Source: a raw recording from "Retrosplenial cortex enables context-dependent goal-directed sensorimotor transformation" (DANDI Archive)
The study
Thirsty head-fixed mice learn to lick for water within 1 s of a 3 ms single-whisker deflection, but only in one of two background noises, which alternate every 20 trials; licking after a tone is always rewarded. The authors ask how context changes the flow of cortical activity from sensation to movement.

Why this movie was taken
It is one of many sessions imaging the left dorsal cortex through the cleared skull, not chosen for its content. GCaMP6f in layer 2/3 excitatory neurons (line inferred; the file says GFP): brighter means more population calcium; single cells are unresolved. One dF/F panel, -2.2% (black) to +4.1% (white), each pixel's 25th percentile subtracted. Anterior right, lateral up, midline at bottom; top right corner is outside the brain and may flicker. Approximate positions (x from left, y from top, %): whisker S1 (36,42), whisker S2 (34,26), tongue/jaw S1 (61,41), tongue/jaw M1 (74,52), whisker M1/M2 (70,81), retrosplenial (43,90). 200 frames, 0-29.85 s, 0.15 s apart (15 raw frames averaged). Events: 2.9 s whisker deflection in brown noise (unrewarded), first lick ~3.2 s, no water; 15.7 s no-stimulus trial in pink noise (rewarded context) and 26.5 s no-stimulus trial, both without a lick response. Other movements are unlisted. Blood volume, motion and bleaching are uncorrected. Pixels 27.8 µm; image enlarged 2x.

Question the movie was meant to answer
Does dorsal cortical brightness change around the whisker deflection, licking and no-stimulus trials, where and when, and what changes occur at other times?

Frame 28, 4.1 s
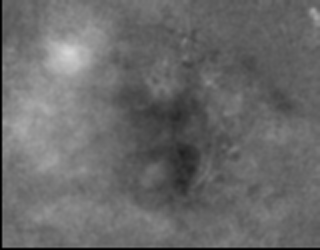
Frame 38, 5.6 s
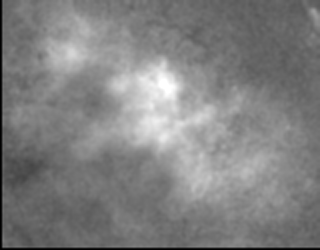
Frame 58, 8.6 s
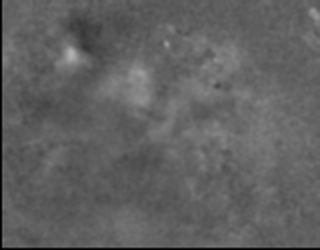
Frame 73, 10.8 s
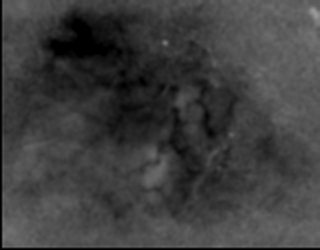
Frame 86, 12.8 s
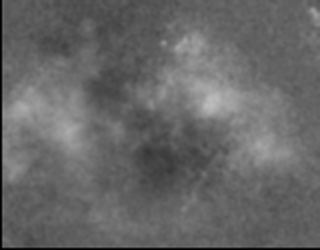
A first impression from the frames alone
A brown-to-pink noise context change probably falls inside this clip, and the probable auditory patch behaves differently before and after 8-10 s. The background gives brown noise at 2.9 s and pink noise at 15.7 s, so the context must change between them (inference; the switch time is not listed). My notes missed this when they said context could not be addressed. In the frames, the patch posterior to S2 flares compactly at 0.8, 3.8-4.2, 5.1 and 7.0-8.6 s, then becomes one of the darkest sites at 10.8-11.8 s. It shows only weaker, more lateral rises near 25.5 and 27.2 s. The unscheduled 9.6 s burst also lies in the window. A changed sound could alter auditory firing, arousal or movement. Nothing in the images marks the switch, and one transition proves nothing.

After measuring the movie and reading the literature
Sound switch probably flashes auditory cortex at 9.45 s
When the background noise probably changed from brown to pink, the mouse's hearing cortex lit up briefly at 9.45 s and a movement-like burst followed, in this mouse and one other, but the fading of that cortex noticed by the first reader had begun more than a second earlier.

The first reader reasoned that the background noise must change between the brown-noise trial at 2.9 s and the pink-noise trial at 15.7 s, and saw the auditory patch flare before about 8 s but not after. The pixels bear this out. The patch averages 2.10% before 9.2 s and 0.43% after 13 s, while the rest of cortex stays near 0.7%. Its largest flares, 3.77% at 5.1 s and 3.65% at 7.5 s, have no later equal.

What cannot be tested here is the cause: there is no sound log, face video, opposite switch, or GFP clip with a switch.

The reader thought nothing marks the switch. Something probably does. At 9.45 s the auditory region jumps within one frame, and the broad movement-like burst peaks a frame later. Alone this would be weak: two other jumps in the clip are nearly as large, and slight image shake is already present. The weight comes from RD044, the only other opened clip going from brown to pink. It has an auditory step at the same frame, and the two maps pick each other out of 199 (r=0.69). So 2 of 2 switch clips show it, and 0 of 4 without a listed change do. Among 10 pairs of GCaMP clips only this pair coincides so closely (p=0.005), but p depends on the region drawn (median 0.036, maximum 0.179 over 60 choices), although frame 64 is the strongest coincidence in all 60. Only the auditory part repeats well. Both clips start 2.9 s before a whisker trial, so a switch about 6.5 s after a block's last trial would fall there in both; that delay is inferred.

The source paper already reports auditory activation within 100 ms of a context transition, averaged over switches, and a supplementary image series appears to plot it (figure not available). Movement after sound in mice and a transient auditory response to changed noise in humans are also known. Little is left as new.

The patch's lasting change is separate. It falls at about 7.5-8.3 s, over a second before the flash, and RD044 also fades early. A switch at 9.45 s cannot cause a fall that precedes it. The darkening at 10.8-11.8 s is cortex-wide, vessel-marked and clipped, like troughs after later bursts with no known sound change; blood volume or arousal is likelier.

So a switch inside the clip is well supported and can probably be timed to 9.45 s; that it changed the patch's behaviour is not shown. Logged sound times over many blocks in both directions, with face video, would decide.

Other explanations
1. Spontaneous or movement-related auditory flare coinciding by chance (about 16%). For: similar-sized jumps elsewhere, shake already in frame 64, ROI-dependent p. Against: same frame and best-matching map in two mice; a burst at 9.6 s in rec_16214563 without the auditory map.
2. An unlisted tone or equipment click at a fixed delay (about 7%). For: bursts near 9.3-9.9 s in four clips. Against: tone trials are listed in another record; RD044's next trial at 14.0 s is too soon for a 6-10 s interval if 9.45 s were a trial; most other trials show no comparable auditory jump near +6.5 s (largest 0.44).
3. Artefact of projection, averaging or excerpting (about 2%). Averaging 15 raw frames blurs timing to 0.15 s but cannot make a local step. Both clips begin 2.9 s before a whisker trial, so the shared frame means a shared delay after the trial; four clips cut the same way lack the step. Display clipping affects 10.8-11.4 s, not frame 64. Subtracting each pixel's 25th percentile shifts levels, not steps.
4. For the lasting drop: slow arousal, licking or blood-volume fluctuation (most likely). For: it starts before the flash; darkening is global and vessel-marked; similar troughs follow other bursts; RD044's auditory ROI is bright again at the end (1.49%). Against: local to the patch after regression in RD039 (p=0.02), same sign in RD044 (p=0.1-0.28, not significant). Per-pixel baseline subtraction can change apparent levels between sites but not the time course within a site; uncorrected haemodynamics could.

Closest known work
Nearest: PMC13313688 (source, opened by passages). Same event, averaged: auditory activation within 100 ms of a context transition plus RSC. It is not stated there, in the passages read, that single switches are visible or that a movement-like burst follows. What is left as new is small: a probable single-switch timing in two clips.
PMC6555798 (opened by passages): human auditory cortex gives a transient peak (average 670 ms) when background noise changes; same principle, but intracranial recording in humans hearing speech.
PMC9905016 (opened by passages): sounds evoke small stereotyped movements in mice that account for sound-evoked V1 activity; discrete sounds, Neuropixels.
PMC13326863 (opened by passages): tones trigger whisking and body twitches, and auditory cortex distinguishes these from spontaneous ones; no noise switch or widefield map.
PMC11330528 (abstract only, from search): task-switching signals in cingulate; different cue and area.

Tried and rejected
- Before/after split at 9.45 s as evidence of a switch effect: rejected; the best split falls at 8.1 s (RD039 patch) and 6.9 s (RD044).
- The 10.8-11.8 s dark patch as auditory silencing: rejected; clipped, global, vessel-marked, with similar troughs after other bursts.
- Movement burst as the switch marker: rejected; bursts near 9.3-9.9 s also occur in rec_16214563 and rec_16214553.
- Medial-posterior/RSC step as a repeatable marker: rejected; rank 1 in RD039, 44 in RD044, and the non-auditory map match ranks 12.
- GFP movie as a strict negative control: it has no listed switch, and large artefacts in the auditory ROI around licks, so it tests only the fixed-frame artefact.
- Correction to my first draft: frame-64 template ranks in clips without a listed change are 11 to 177, not 180.
- First script failed on an import.

